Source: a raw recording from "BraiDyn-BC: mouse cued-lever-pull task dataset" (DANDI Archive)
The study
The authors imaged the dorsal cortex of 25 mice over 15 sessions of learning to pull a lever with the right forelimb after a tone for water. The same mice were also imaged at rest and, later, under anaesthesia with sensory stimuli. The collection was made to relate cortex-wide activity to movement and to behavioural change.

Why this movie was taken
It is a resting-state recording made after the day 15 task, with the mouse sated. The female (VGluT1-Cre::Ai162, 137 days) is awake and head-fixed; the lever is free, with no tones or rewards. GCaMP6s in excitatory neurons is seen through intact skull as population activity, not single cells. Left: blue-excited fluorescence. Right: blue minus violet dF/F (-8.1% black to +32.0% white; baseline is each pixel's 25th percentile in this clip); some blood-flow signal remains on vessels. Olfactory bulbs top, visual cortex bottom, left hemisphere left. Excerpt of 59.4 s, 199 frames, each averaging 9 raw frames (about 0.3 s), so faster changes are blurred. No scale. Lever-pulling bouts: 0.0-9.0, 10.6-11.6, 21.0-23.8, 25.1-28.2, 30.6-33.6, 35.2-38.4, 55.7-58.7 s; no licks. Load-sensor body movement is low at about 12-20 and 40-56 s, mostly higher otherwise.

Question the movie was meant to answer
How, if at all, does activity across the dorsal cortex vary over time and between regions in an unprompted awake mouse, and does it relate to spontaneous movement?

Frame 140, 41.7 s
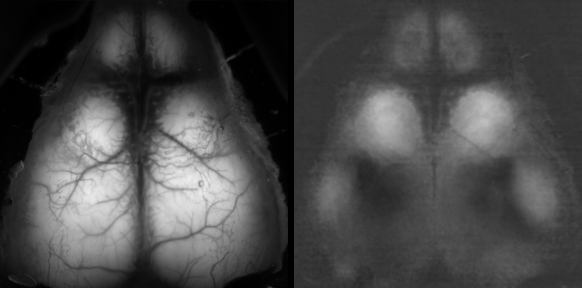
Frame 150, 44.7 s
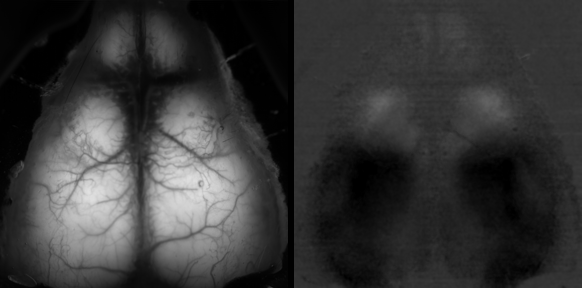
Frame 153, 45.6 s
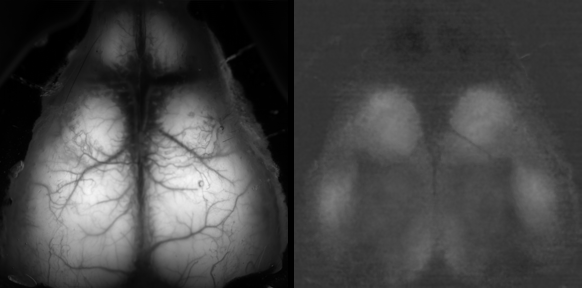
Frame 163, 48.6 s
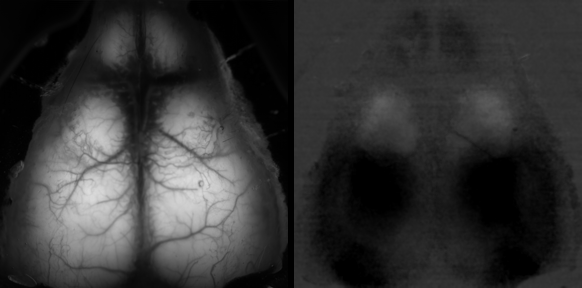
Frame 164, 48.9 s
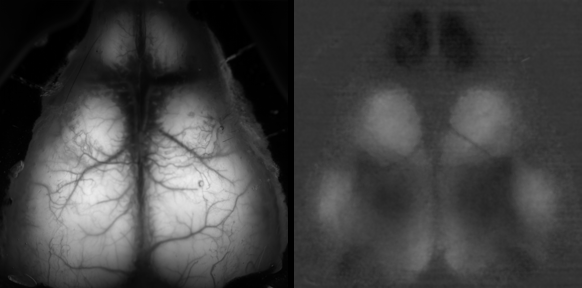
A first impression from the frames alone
Brief retrosplenial flashes at recovery from quiet-state silence. Seen: broad bands on both sides of the dark sinus rise at 45.3 s as the cortex leaves a trough, again with frontal cortex at 46.5 and 47.4 s, and strongly at 48.9 s directly after the second trough. By 49.2 s the retrosplenial band has largely faded while the lateral patches remain bright. They differ in shape from the thin vessel lines of movement. Inference: a short medial-network event may accompany some down-to-up transitions, possibly related to hippocampal output, because retrosplenial cortex is strongly linked to the hippocampal formation. The movie has no hippocampal signal, so this link is a guess. An alternative is a common thalamic rebound with faster decay medially.

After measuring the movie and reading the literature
Midline cortex flashes after lulls in stillness
In one 15-second still period of one mouse, the cortex repeatedly dipped in activity and, after 7 of 11 dips, a strip along the midline brightened within a third of a second and quickly faded; only once did it clearly light up before the side areas.

The tests that would settle cause and order cannot be run: no hippocampal, EEG or face signal, no unbinned frames, and violet only by reconstruction. Two runnable tests went against a general "medial-first" claim: strict medial-first order holds in 1 of 11 recoveries, and trough-locked flashes barely appear elsewhere.

What is seen is solid. When this mouse stopped moving after 40 s, its cortex sank repeatedly into short troughs. Retrosplenial cortex (RSC), in bands beside the sinus, flashed one frame after 7 of 11 troughs, and 7 of 7 flashes followed a trough, where 22% of frames fall by chance. RSC went from -4.4 to 8.5% at 45.3 s, peaked at 12.8% at 47.4 s, and at 48.9 s reached 6.9% before falling to 1.3% with lateral cortex still at 7.5%. The bands are broad, bilateral and present in raw blue; reconstructed violet barely moves and shifts are at most 0.07 px.

Order is weaker. At 45.3 s RSC and medial frontal cortex are lit while lateral and parietal cortex are below baseline. Elsewhere areas rise within the same frame, and RSC was earlier than frontal cortex in only 2 of 11. RSC exceeds what other areas predict in the same frame by 2.65% (p=0.02), but by only 0.67% (p=0.04) once their neighbouring frames are allowed. Much of the effect is thus sharper RSC kinetics, close to the reader's own alternative of a common rebound with faster medial decay. RSC changes lead lateral ones in both quiet bouts, not in activity, which either view predicts.

Could processing make it? Nine-frame averaging is common to all pixels, so it cannot by itself create the 45.3 s difference, but it hides order below 0.3 s and may merge short flashes. Subtracting violet cannot, since raw blue shows it. The per-pixel baseline changes levels, not timing. The excerpt is 59.4 s of a 10 min recording, so frequency is unknown.

Generality: 1 of 4 troughs at 12-20 s, 0 of 4 in activity, and 0 of 13, 0 of 23, 1 of 21 and 0 of 10 in four other movies, where sustained stillness is rare. A medial band is visible in all four, in chosen frames.

The inferred reading is a synchronised quiet state in which the midline network joins recoveries briefly. Hippocampal drive is untested. The passages of the source paper I read do not report this. Nearest is PMC7096182, with RSC-dominant, medial-to-lateral activation around ripples in sleep and anaesthesia; what remains new is one calcium example in one still mouse.

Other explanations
1. Common rebound of all areas with faster medial dynamics. For: fits 10 of 11 recoveries; the residual falls from 2.65 to 0.67 with time-shifted regressors; 48.9 s rises together, RSC fades first. Against: frame 152 (45.3 s) differs at onset. About 50%; overlaps with the best explanation. A thalamic origin is untested.
2. Hippocampal (ripple/subicular) drive. For: ripples couple to RSC packet onset in awake mice (PMC7181800). Against: awake agranular RSC voltage mostly falls after ripples (PMC9876570); cortex can lead ripples (PMC7096182). No hippocampal signal, so it cannot be tested. About 20%.
3. Blood flow/sinus. Against: flat reconstructed violet, broad shape. Below 3%.
4. Brain motion. Against: shifts at most 0.07 px. Below 2%. Whisker, face or eye movement not in this file: about 15%.
5. Epileptiform events. The paper reports no such signs in its animals. Below 5%.

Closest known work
PMC7096182 (opened, passages): nearest. Wide-field voltage/glutamate imaging in sleep and urethane; RSC most strongly modulated around ripples, activation medial to lateral over about 30 ms, ripple power tied to up/down transitions. Same: RSC prominence at recoveries. Differs: ripple-triggered averages, sleep/anaesthesia. Its 30 ms order is ten times finer than my frames.
PMC7181800 (opened, passages): awake head-fixed granular RSC alternates near-silence and activity packets; ripples couple to packet onset. Differs: probes, 3-10 Hz, no cortical map.
PMC9876570 (opened, passages): awake; agranular RSC voltage mostly falls after ripples.
PMC11116703 (opened, passages): wide-field calcium RSC components, strongest in deep anaesthesia, weaker awake; not trough-locked.
PMC9653484 (abstract only): occipital/RSC activation in REM sleep.
Left as new: only a calcium example in a nominally awake still mouse, locked to cortex-wide troughs.

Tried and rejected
Rejected: vessel contamination (reconstructed violet); motion.
Went against a medial-first reading: strict order 1 of 11; RSC earlier than frontal in 2 of 11; residual mostly lost with time-shifted regressors; no trough-locking in other movies; residual test not significant in 12-20 s (p=0.074) or in other mice. 
Uninformative: frame-152 template scan, hits scattered through all states. 
Needed but impossible here: unbinned onset timing, measured violet channel, EEG/EMG, hippocampal recording, the full 10 min. A failed script was rerun.

